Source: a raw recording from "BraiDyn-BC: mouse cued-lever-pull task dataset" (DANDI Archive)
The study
An open collection pairing wide-field calcium imaging of the mouse dorsal cortex with behavioural measurements over 15 sessions, in which 25 water-restricted, head-fixed mice learn to pull a lever with the right forelimb within 1 s of a tone for water.

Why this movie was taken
One of many recordings, not chosen for what it shows. Awake male VG1-GC#78 (VGluT1-Cre::Ai162, 218 days), training day 15. GCaMP6s in excitatory neurons, seen through intact skull, reports population calcium, not single cells. Olfactory bulbs at top, visual cortex at bottom, left hemisphere on left. Left panel: blue-excited fluorescence, fixed contrast. Right panel: blue minus violet dF/F (brighter = more active), relative to each pixel's 25th percentile in the clip, -8.1% (black) to +27.0% (white); some blood-flow signal remains on vessels. Each frame averages 9 raw frames (about 0.3 s), blurring faster events; 0-59.4 s; spatial scale not recorded. Tones (0.2 s): 3.8 and 57.2 s (successful pulls; water 4.0, 57.6 s), 38.0 s (missed). Pulling bouts include 3.9-5.6, 11.8-16.7, 23.5-26.1, 31.0-34.5, 39.1-42.5, 44.6-48.3, 57.5-59.4 s, with others and licking between. Load-sensor movement varies throughout.

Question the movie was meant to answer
How, if at all, does activity across the dorsal cortex relate to tones, lever pulls, licking, water and body movement?

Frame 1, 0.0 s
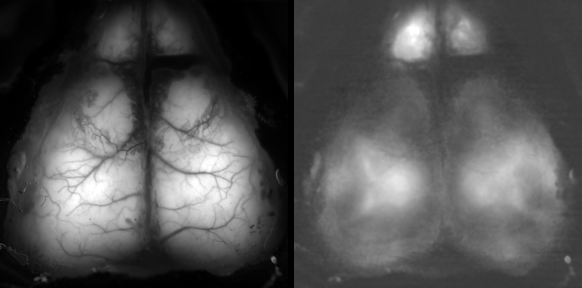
Excitatory neurons across the dorsal cortex of this awake mouse carry GCaMP6s, which brightens when spiking and synaptic input raise calcium, so each pixel sums many cell bodies and a great deal of neuropil. Both hemispheres are in view, from frontal motor areas through somatosensory and parietal cortex to visual cortex, with the olfactory bulbs in front. These areas are linked by long-range, callosal and thalamic connections. In a trained mouse, a tone should recruit auditory pathways and then the motor and forelimb sensory areas that drive and monitor the right-paw pull, mainly in the left hemisphere; licking, reward and general movement add their own, often bilateral, signals. The recording tests how these can be told apart.

The cortex is already active nearly 4 s before the first tone. Calcium is raised about 15–20% in a roughly mirror-symmetric zone of medial somatosensory and adjoining parietal cortex, probably limb and trunk territory, somewhat stronger on the left, while frontal motor cortex sits close to its baseline and visual cortex is only modestly raised. The bulbs are also strongly active, perhaps driven by sniffing. A brief uncued pull and a lick contact are recorded in this same moment, so the limb activity may be feedback from movement. Its bilateral spread suggests the whole body rather than the right paw alone, but one frame cannot decide.

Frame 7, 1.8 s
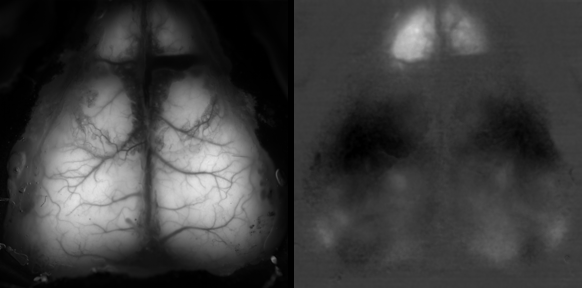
The cortex is leaving its active state about 2 s before the tone. Excitatory activity in medial somatosensory and parietal cortex holds for roughly the first 0.6 s, then subsides on both sides, leaving only a small remnant in each hemisphere. Forelimb, orofacial sensory and adjoining lateral frontal cortex fall further, to well below their low reference level. This drop starts on the left at about 0.9 s and is bilateral by 1.8 s. Excitatory drive has probably been withdrawn as the mouse settles: the load sensor goes quiet in these seconds, and no pull or lick is recorded. Calcium clearance and GCaMP6s unbinding should smooth the fall.

The decline is not uniform. A compact anterior frontal patch on each side rises briefly at 1.5 s, while sensory cortex is falling, then fades by 1.8 s, so frontal cortex does not simply follow the shutdown. Posterolateral patches, near the border of visual and auditory cortex, outlast their surroundings from about 1.2 s, too early to be tone-evoked. The bulbs lose about a third of their signal but stay strongly active, so their drive is at least partly separate from whatever sets the cortical state.

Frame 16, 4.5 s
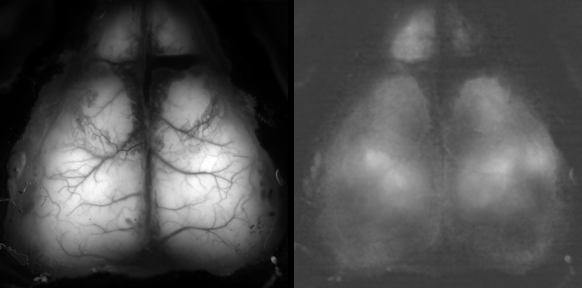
The cortex goes from a quiet, posteriorly suppressed state to broad bilateral activation as the mouse hears the tone, pulls and gets water. About a second before the tone, frontal motor and lateral somatosensory cortex, probably whisker territory, become active on both sides while medial limb and trunk areas stay low. This cannot be tone-evoked, and no lick or pull is recorded and the body is nearly still, so whisking or spontaneous activity fits better than licking. By 3.3 s most of this has faded, and posterior cortex has dipped, deepest in visual areas by 3.6 s.

Anterior frontal cortex then rises first, from 3.6 s, a frame that spans the tone, to about 9% by 3.9 s, when limb areas are only reaching reference. By 4.2 s excitatory activity has risen almost everywhere, and by 4.5 s it concentrates in probable forelimb, hindlimb and trunk somatosensory cortex as frontal cortex eases slightly. The frontal lead fits preparation or initiation of the pull; feedback from the moving limbs and body probably drives the later peak. Right orofacial sensory cortex rises too, as licking begins at 3.9 s. The right paw should favour the left hemisphere, yet the right is nearly as active, so posture, licking and arousal likely contribute. Tone, pull and water fall within 0.2 s, too close to separate here. The bulbs weaken, especially the right, so they do not follow the cortical surge.

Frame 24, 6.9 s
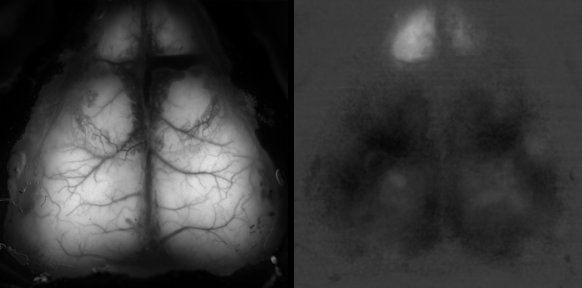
Somatosensory cortex sustains its response through the pulling bout, then excitatory activity collapses across both hemispheres. Frontal motor cortex has mostly faded by 5.4 s, earlier on the left, while limb and trunk sensory areas and adjoining parietal cortex stay active to about 6.0 s. This fits continuing feedback from the moving body outlasting the strongest motor drive, although pulling and licking both last until 5.6 s. The probable left forelimb area weakens while a more medial hindlimb or trunk focus persists. The right hemisphere becomes the stronger side, with added activity in right orofacial sensory cortex. Contralateral right-paw feedback alone cannot explain this; licking probably accounts for the orofacial part, and left-paw bracing or posture could contribute to the rest.

Between 6.0 and 6.6 s the sensory signal drops sharply, soon after the bout ends. By 6.9 s forelimb and lateral frontal cortex are below reference, with faint medial sensory remnants, resembling the 1.8 s trough. Withdrawn thalamic and cortical drive is likely. The bulbs stay active, especially the left, again independent of this cortical shutdown.

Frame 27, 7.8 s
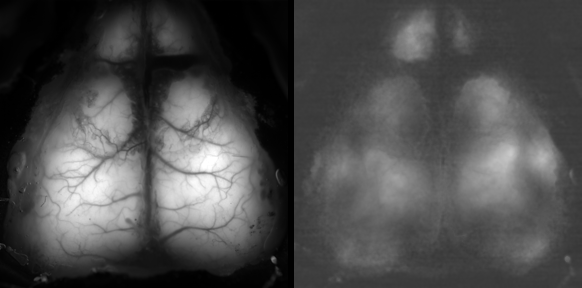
The cortex switches back on without a tone as the mouse makes a brief self-initiated pull (7.3–7.6 s) and licks (7.3–8.7 s), and frontal motor areas lead. By 7.2 s, a frame that includes the pull's start, excitatory neurons in anterior frontal cortex are just above reference on both sides, slightly more on the right, while the probable forelimb sensory areas are still in their trough. Frontal activity grows by 7.5 s, joined by lateral sensory cortex, clearest on the right. Limb and trunk sensory cortex surges only by 7.8 s, when frontal activity is levelling off.

This order fits a self-initiated movement: motor cortex engages first, then sensory feedback, plus motor-to-sensory input, recruits somatosensory cortex. The strong right orofacial response fits the licking. The equally strong right forelimb response argues against a purely right-paw action and suggests left-limb or postural involvement. Posterolateral visual and neighbouring areas also rise, probably with arousal or movement. The bulbs barely change, so the cortical restart again bypasses them.

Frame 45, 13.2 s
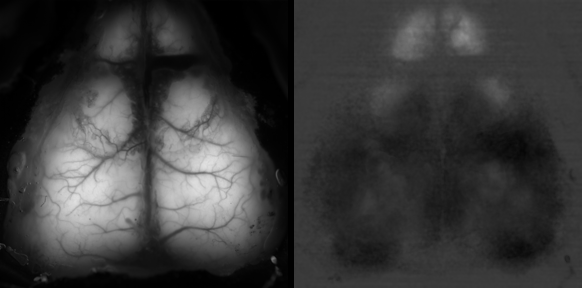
Somatosensory cortex stays active for about 5 s without a tone, then excitatory activity collapses although the lever is still listed as pulled. Frontal motor activity fades by 8.7 s, while probable limb and trunk areas strengthen on both sides and peak around 9.3 s, consistent with sensory feedback outlasting motor initiation. The balance then shifts from right to left: from 9.9 s the probable left forelimb area leads, through a brief pull at 10.3 s, and at 11.4 s it is the strongest cortical focus, with frontal and visual areas rising again. This lateralisation fits right-paw contact with the lever before the bout listed from 11.8 s. Right orofacial cortex rises with the licks at 10.4–11.1 s.

Between 12.3 and 13.2 s calcium falls below reference, first in posteromedial and lateral frontal cortex and then across sensory and visual cortex, while small anterolateral frontal patches stay raised. Pulling is listed until 16.7 s, so such troughs need not mark a bout's end. The load sensor falls to a fifth of its average here and licking has stopped, so the mouse is probably holding the lever with its body still; the frontal patches then fit waiting or planning better than licking. The right bulb recovers, and both bulbs dim about when the cortex does at 10.5 and 13.2 s, so they are not fully independent.

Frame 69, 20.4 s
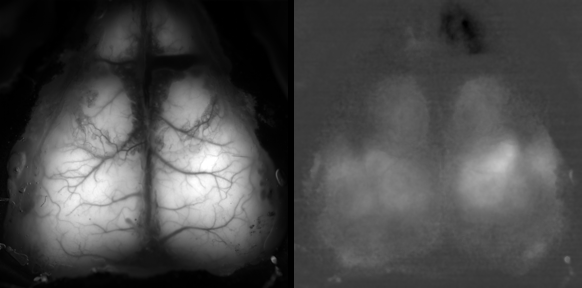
Posterior cortex sinks into its deepest trough yet while the lever is still listed as pulled but the body is nearly still, then somatosensory cortex rebounds twice. Visual calcium is very low by 14.4 s, and limb, trunk and lateral sensory areas bottom out at 15.6 s. Frontal motor cortex is not steadily active but flares briefly on both sides, at 14.1 s together with faint barrel patches and at 15.0 s alone, returning to reference between. Frontal circuits can therefore fire while sensory drive is withdrawn; no licks accompany these flares.

From 15.9–16.2 s, as licking starts at 15.8 s and while pulling continues, sensory cortex surges on both sides, most strongly in the probable right forelimb area, which peaks about 17.1 s. That focus outlasts the rest at 18.0 s, and lateral sensory cortex drops by 19.2 s. Frontal cortex recovers by 19.5 s, just before a new pull at 19.8 s with licking, and a similar right-sided sensory surge follows by 20.4 s. Body movement rises with the first surge and is minimal between the two. The repeated right-sided peak suggests left-paw bracing or release, or a postural shift, rather than right-paw feedback alone.

The right bulb falls below its reference by about 18.6 s, before the left fades. Uneven nasal airflow could explain this.

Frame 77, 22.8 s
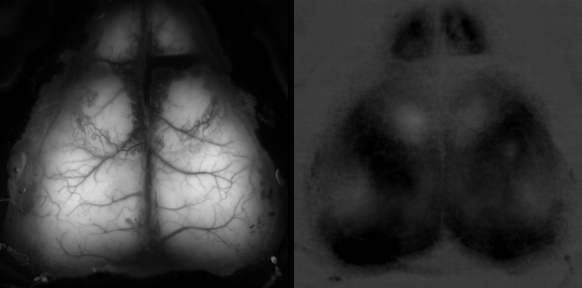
The cortex switches from a limb-and-trunk pattern to a brief frontal-whisker pattern, then shuts down. Until 21.6 s, after the pull at 19.8–20.7 s has ended, excitatory activity narrows to medial somatosensory cortex as frontal motor and then visual areas sink below reference. The right forelimb-to-trunk zone stays strongest, consistent with a sustained posture or left-paw contact.

By 21.9 s, frontal motor and lateral sensory cortex, probably barrel plus adjoining face cortex, flare on both sides within one 0.3 s step, while the right forelimb focus persists and visual cortex stays suppressed. Limb activity falls only at 22.2 s, and by 22.5 s only posteromedial frontal and lateral patches remain. No lick or pull is recorded during the flare, so licking is unlikely. Barrel cortex strongly innervates whisker motor cortex, and stimulating frontal cortex makes mice whisk on both sides (PMC5798595), so a burst of whisking is a good guess, though a spontaneous event could also explain it.

At 22.8 s nearly all sensory cortex is below reference and the body is nearly still, 0.7 s before the next listed bout, without the left forelimb rise seen at 11.4 s. That rise is therefore not a consistent prelude to pulling. Both bulbs, briefly active around 21.0 s, are now low too.

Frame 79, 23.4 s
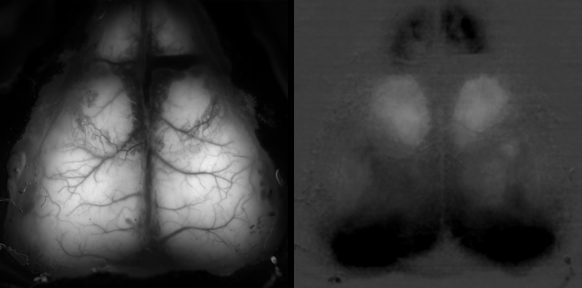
Frontal motor cortex switches on in both hemispheres as a pulling bout begins without a tone, before the sensory areas respond strongly. At 22.8 s only a posteromedial frontal focus, stronger on the left, stands above reference. Limb sensory cortex recovers toward reference by 23.1 s while lateral sensory cortex sinks a little further, then excitatory activity rises abruptly across anterior and medial frontal cortex, with the right matching the left. The patches' crisp edges follow vessels and bone, so they need not be area borders.

This repeats the frontal-first order of 7.2 s, again next to a listed pull, at 23.5 s, and fits motor preparation or initiation. Frame averaging could include the first pull movement; the first lick contact comes only at 23.8 s. The bilateral rise suggests shared planning or whole-body movement rather than a command confined to the right paw.

Limb sensory cortex is only near reference, slightly higher on the right, so strong limb feedback has not yet arrived. Visual cortex sinks further, probably through suppression, and the bulbs stay low.

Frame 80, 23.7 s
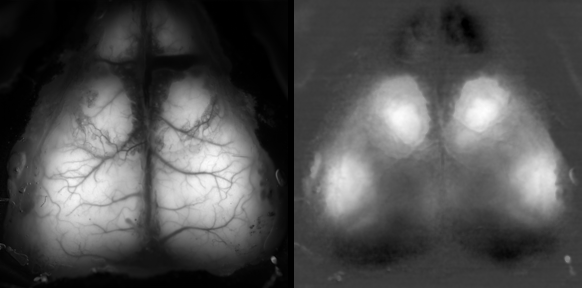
Frontal motor and lateral sensory cortex ignite together in both hemispheres as the pulling bout gets under way. Within one 0.3 s step, excitatory activity builds into a strong posteromedial frontal focus on each side, about 21%, and lateral sensory cortex, barrel and adjoining face territory, jumps from near reference to almost the same level. So steep a rise fits synchronous neuronal calcium better than slower blood flow.

Probable forelimb areas rise about half as far, and hindlimb and trunk areas less still; the left forelimb area does not stand out although pulling began at 23.5 s. This is the frontal-whisker pattern of 21.9 s, now stronger, so the frontal onset I linked to pull preparation at 23.4 s may instead, or also, reflect whisking. Licking starts at 23.8 s, within this frame, and could add to the face response, but the earlier flare had no licks. Whisker feedback and motor-to-sensory input could both drive the lateral surge; the frames cannot separate them.

Visual cortex is recovering but remains below reference. The left bulb has returned much closer to reference while the right stays low, so the bulbs differ again.

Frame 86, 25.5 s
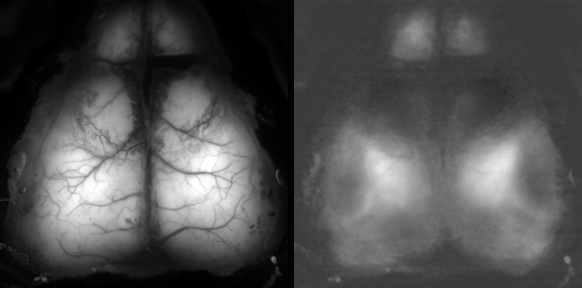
The cortex hands activity from the frontal-whisker network to limb and trunk sensory areas while pulling continues. Frontal motor and barrel areas lose about a third of their signal by 24.0 s and most of it by 24.6 s, so the earlier flare was brief. Probable forelimb and hindlimb areas rise by 24.3 s, slightly more on the right, and from 24.6 s stay high on both sides. The load sensor records body movement at about three times its average in these seconds, so paw contact, stance and whole-body movement probably feed this response; the bilateral pattern again argues against right-paw feedback alone.

Anterolateral sensory patches, probably nose or mouth territory, join around 24.3–24.6 s, during the licking recorded at 23.8–24.7 s, and fade after it stops. By 25.5 s barrel cortex is a quieter island bordered by active limb, probable trunk and lateral cortex, strengthening the case that whisker circuits carried the lateral flare, and frontal motor cortex is close to reference although the bout lasts to 26.1 s. Frontal activity therefore tracks onset or whisking better than continued pulling.

Visual cortex climbs slowly above reference. Both bulbs rise by 25.2 s, the right from well below reference, perhaps with renewed sniffing, while limb cortex is steady.

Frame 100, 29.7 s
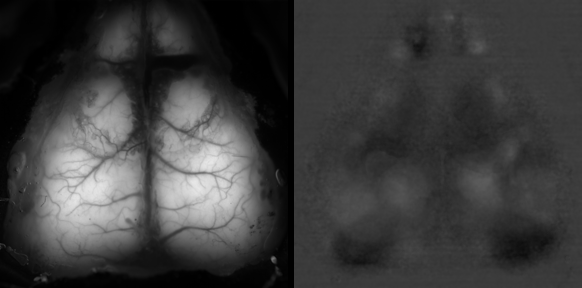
Limb and trunk sensory cortex fades after the bout ends at 26.1 s, then is driven again by a second, uncued pull (27.5–28.6 s). Frontal motor cortex sinks well below reference by 26.1–26.4 s, and barrel cortex follows by 27.0 s, deepest on the right, while limb activity falls to about half. Their shared quiet fits a lull in whisking, and stance or lingering calcium probably keeps body areas partly engaged.

Anterolateral frontal cortex recovers by 27.3 s, just before the pull, and licking joins at 27.6–28.0 s with lateral face cortex. By 28.2 s a compact focus, probably right forelimb cortex, strengthens while its left counterpart rises much less. For a right-paw pull this again suggests left-paw use or bracing. By 28.8–29.1 s frontal cortex is low again, yet this focus persists, so sensory activity outlasts frontal activity. Anterolateral frontal patches flare once more at 29.4 s, without a lick or pull, as sensory excitation collapses; by 29.7 s only faint medial remnants are left and visual cortex is lowest, perhaps through a state change.

The bulbs are deeply low at 27.3–27.9 s as frontal cortex recovers, and raised at 29.1 s as it dips, which weakens a single shared vascular explanation.

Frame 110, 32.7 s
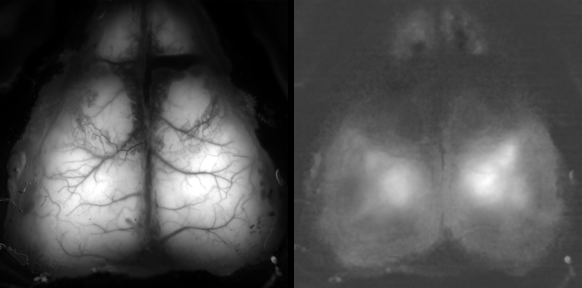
Anterolateral frontal cortex activates alone while sensory cortex is suppressed, and then limb and trunk areas are recruited in sequence during a pulling bout without a tone. At 30.3 s compact patches rise on both sides, at probable anterolateral motor cortex, which in other mice supports licking and its planning (PMC8285666). Lateral sensory cortex sinks deeply and the medial remnants vanish. No lick contact is recorded between 28.0 and 31.1 s, so the patches fit planning or waiting better than licking itself. They dim at 30.6 s but are raised again, and spreading, at 30.9–31.2 s as pulling begins at 31.0 s. The posteromedial focus of 23.4 s is absent, so pulls do not share one fixed frontal prelude.

By 31.2 s excitatory activity is raised almost everywhere, including visual cortex, and lateral face cortex joins as licking starts at 31.1 s, consistent with movement or arousal. Frontal signal fades by 31.8 s as the probable right forelimb area stands out; by 32.7 s the strongest response lies in more medial hindlimb or trunk cortex on both sides, with body movement about twice its average. Sensory feedback probably spreads from paw to stance and posture. The right forelimb focus, faintly visible before the bout, again suggests left-paw support.

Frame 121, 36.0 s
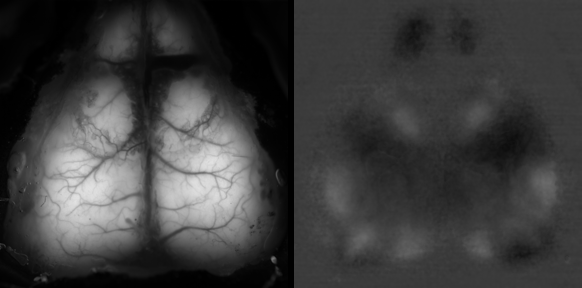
Limb and trunk sensory cortex builds to its strongest response of this bout, shuts down soon after pulling stops, and gives way to a one-frame frontal-whisker flare. Excitatory activity grows until about 34.2 s, again stronger on the right, and extends along a posterolateral arm, probably trunk and neighbouring parietal cortex, around a quieter barrel cortex. Sustained stance and paw feedback probably feed it, with little whisking.

Anterolateral frontal cortex falls to or below reference by 33.9–34.2 s on both sides, although pulling is listed to 34.5 s. The territory active before this bout is therefore not needed at a high level to keep it going, which suits planning better than continuous pull drive.

Sensory activity is still high at 34.8 s and largely gone by 35.4 s. At 35.7 s posteromedial frontal and barrel cortex jump together on both sides, to about 9 and 12%, while limb areas keep falling. No pull or lick is recorded and the tone is still 2 s away, so this flare is neither cued nor lick-driven; whisking is again the likely guess. By 36.0 s limb cortex is below reference, deepest in right anterolateral sensory cortex, and the small bilateral frontal and lateral patches are what is left of the flare. Both bulbs brighten as frontal cortex dips, then dim below reference as sensory cortex collapses, possibly with sniffing.

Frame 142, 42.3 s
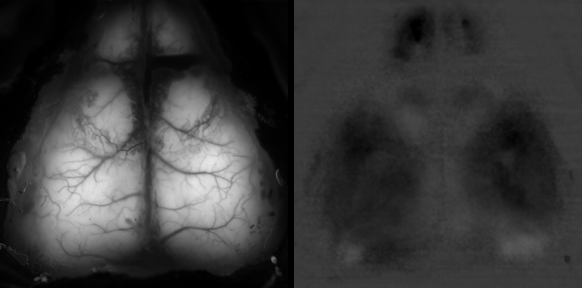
The mouse misses this tone with frontal cortex already active and limb cortex suppressed, then pulls just too late. By 37.2 s, before the tone, excitatory activity is strong across frontal motor cortex on both sides, about 15%, with visual cortex mildly raised. The body is almost motionless and no lick is recorded until 39.1 s, so this frontal activity fits waiting, planning or small facial movements rather than licking. At 38.1 s, around the tone, it has eased and probable limb and trunk cortex is far below reference. By 38.4 s anterolateral frontal cortex rises again with the lateral face areas. This could be a response to the tone or the start of the late pull; equal rises occur without tones. Frontal engagement did not guarantee a timely pull.

By 39.0 s, frontal and, more weakly, barrel areas are active together as visual cortex stays low, just before pulling and licking at 39.1 s. By 40.2 s, activity has shifted to limb, trunk, face and visual cortex, peaking in probable right forelimb cortex. This resembles the broad response at 4.5 s but follows a miss, so water reward is probably not required; movement feedback and arousal suffice as explanations.

Sensory cortex is below reference at 41.4 and 42.3 s although pulling continues, again separating cortical troughs from bout ends. The bulbs rise with the broad activation, then fall.

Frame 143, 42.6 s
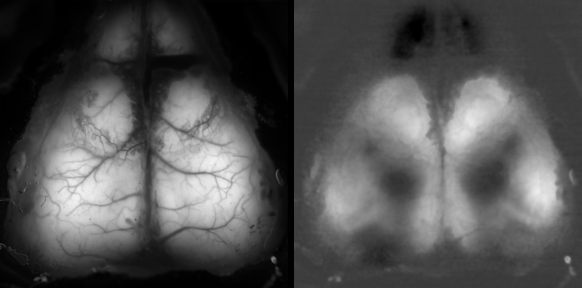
Frontal motor and barrel cortex flare together on both sides just as the pulling bout ends, while limb and trunk cortex stays quiet. Within one 0.3 s step, excitatory activity jumps from at or below reference to a strong posteromedial frontal focus and a lateral sensory focus, stronger on the right. Probable forelimb, hindlimb and trunk areas remain near reference, leaving a dark island between the two active zones. So selective and fast a rise fits synchronous neuronal calcium better than blood flow.

This is the frontal-whisker pattern seen at 21.9, 23.7 and 35.7 s, but here pulling is listed to stop at 42.5 s, so it is not specific to pull onset. No lick contact is recorded between 39.9 and 43.2 s, so licking is unlikely. Whisking is the better guess, though lever release or a spontaneous event could contribute. Strips beside the midline, probably retrosplenial cortex, now join strongly; in other mouse work this area sends excitatory input to anterior cingulate cortex (PMC11801709). Visual cortex stays near reference, lower on the left, and both bulbs remain low, especially the left, unaffected by the cortical flare.

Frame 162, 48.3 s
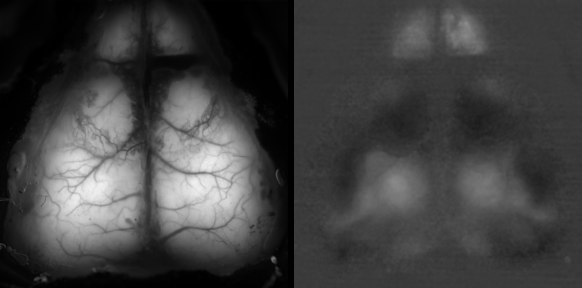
The cortex reverses its map: whisker and frontal territories fall quiet while limb and trunk sensory cortex carries the next pulling bout. By 43.5 s the frontal-whisker flare has given way to modest, nearly uniform activity with small raised visual patches. Licking begins at 43.2 s, and from then probable nose or mouth cortex, stronger on the right, and limb and trunk areas climb together, more than a second before the pull listed from 44.6 s. The limb rise therefore does not wait for the lever; licking, paw placement or posture probably starts it.

From 45.6 to 47.4 s excitatory activity stays high in both limb-trunk zones, outlining a quieter barrel cortex, while anterolateral frontal cortex sinks, deepest on the right at 46.5 s. Body movement is at three times its average here, so vigorous whole-body movement as well as paw and stance feedback is likely, with little need for high frontal drive. The left core slightly leads at 45.6–46.5 s, as right-paw feedback might predict, but the right leads by 47.4 s, so right-sided dominance is not fixed.

By 48.3 s, as pulling ends, only weak medial foci remain. The bulbs recover before the limb peak and outlast this drop, though the left dips alone at 45.6 s, perhaps through uneven airflow.

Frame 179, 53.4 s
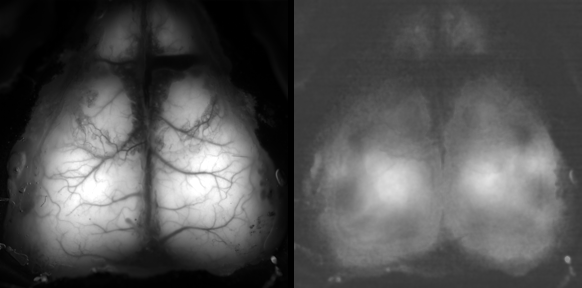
Limb and trunk sensory cortex shuts down, then surges twice, each time with uncued movement. Anterolateral frontal patches stand out at 48.6–48.9 s, without licks or a pull, and have nearly faded by 49.2 s, when anterolateral sensory cortex falls far below reference, deepest on the right. Body movement is low. This resembles 30.3 s: frontal islands in a sensory trough just before a pull.

A pull (49.5–51.2 s) and licking (49.7–50.5 s) follow. By 50.1 s excitatory activity flares in far-lateral sensory cortex, stronger on the right, with anterior frontal cortex. This flare lies in front of the quieter probable barrel cortex, so nose or mouth territory and licking fit better than whisking. By 51.0 s limb, trunk and visual areas are raised, and the left limb-trunk core leads by 51.3–51.6 s as posteromedial frontal cortex sinks. Body feedback thus again outlasts frontal activity.

After an incomplete lull at 52.2–52.5 s that spares visual cortex, licking resumes at 52.7 s and both limb-trunk zones surge by 53.1–53.4 s, with moderate frontal activity and a brief pull at 53.4 s. The limb rise starts before this pull, so licking, posture or preparation must contribute. The bulbs rise strongly with the first surge but are only weakly raised so far in the second.

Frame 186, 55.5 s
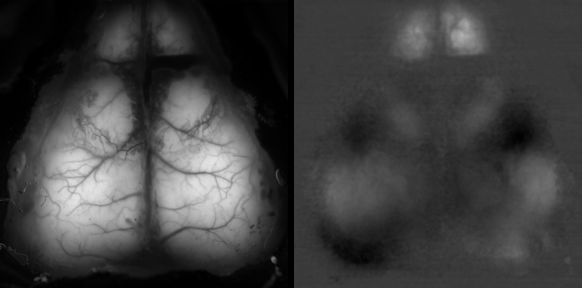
The cortex switches from a limb-and-trunk pattern to another brief frontal-whisker pattern, then quietens. Excitatory activity in both limb-trunk zones strengthens until about 54.3 s, peaking on the left around quiet barrel cortex, while right anterolateral frontal cortex falls. The pull at 53.4 s and the licking to 53.7 s are over, so posture or lingering movement probably sustains the zones, and their left bias again shows that right-sided dominance is not fixed.

The map then inverts within about 0.6 s. By 54.9 s the limb zones weaken as barrel cortex fills in, and by 55.2 s compact frontal foci and barrel cortex, strongest on the right, stand out on both sides. No lick or pull is recorded and the tone is still 2 s away, so the flare is neither lick-driven nor tone-evoked; whisking remains the best guess. By 55.5 s only weaker remnants persist, while right anterolateral sensory and left posterior visual cortex drop below reference.

The bulbs brighten strongly by 54.6–54.9 s, about half a second after the limb peak. Sniffing, which is phase-locked with whisking in exploring rodents (PMC4887653), could explain this, but earlier flares occurred with quiet bulbs.

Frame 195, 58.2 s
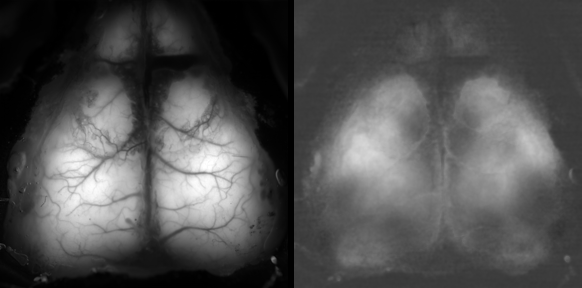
The cortex enters this successful trial with frontal areas already active, then shifts toward sensory areas as the mouse pulls and gets water. After a trough at 55.8 s, deepest in right anterolateral sensory cortex, excitatory activity rises in frontal motor cortex by 56.4 s. At 56.7 s frontal and barrel areas flare together to about 18% on both sides, the strong frontal-whisker pattern, while visual cortex is far below reference; by 57.0 s the barrel part has already halved. The body is nearly still and no lick comes until 57.7 s, so whisking or anticipation fits better than licking. Similar frontal activity preceded the miss, so it does not predict success.

Around the tone barrel activity fades but anterolateral frontal cortex stays high, rising slightly to 16% at 57.3 s, with no distinct auditory response. Near pull onset and water, frontal signal eases and posterior cortex recovers. By 58.2 s sensory cortex peaks in probable left forelimb and adjoining mouth territory, with right mouth territory also strong and right forelimb clearly weaker. Right-paw feedback plus the licking recorded from 57.7 s fits this better than earlier right-biased peaks. Brightened vessel outlines suggest some blood-flow or motion contribution. The left bulb dips, then recovers.

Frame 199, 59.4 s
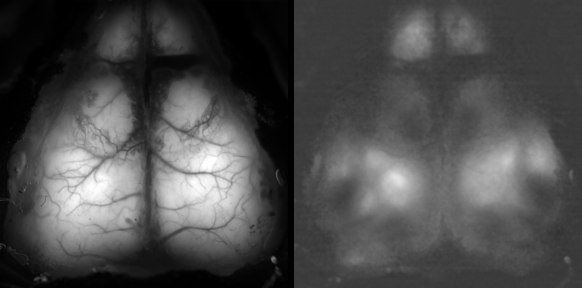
Somatosensory cortex carries the end of the clip as frontal drive fades, although the mouse is still pulling and licking. Excitatory activity in frontal motor cortex declines steadily on both sides, from about 8% at 58.5 s to only slightly above reference by 59.4 s. On the left, the probable forelimb focus active since 58.2 s holds until 58.8 s, and the peak then moves to more medial hindlimb or trunk cortex by 59.1 s, as if feedback shifts from paw to stance. The right limb zone strengthens too, around quiet barrel cortex. A right lateral patch, probably nose or mouth territory, outlasts its left counterpart while licking of the water continues.

The bulbs rise from 58.8 s, more on the left, as frontal cortex falls, possibly with renewed sniffing.

Across the clip, limb-trunk activity follows the load sensor closely (r about 0.8 in 2 s averages) and face cortex rises with every lick bout, with or without tones or water. Movement and posture therefore explain these maps better than task events alone.

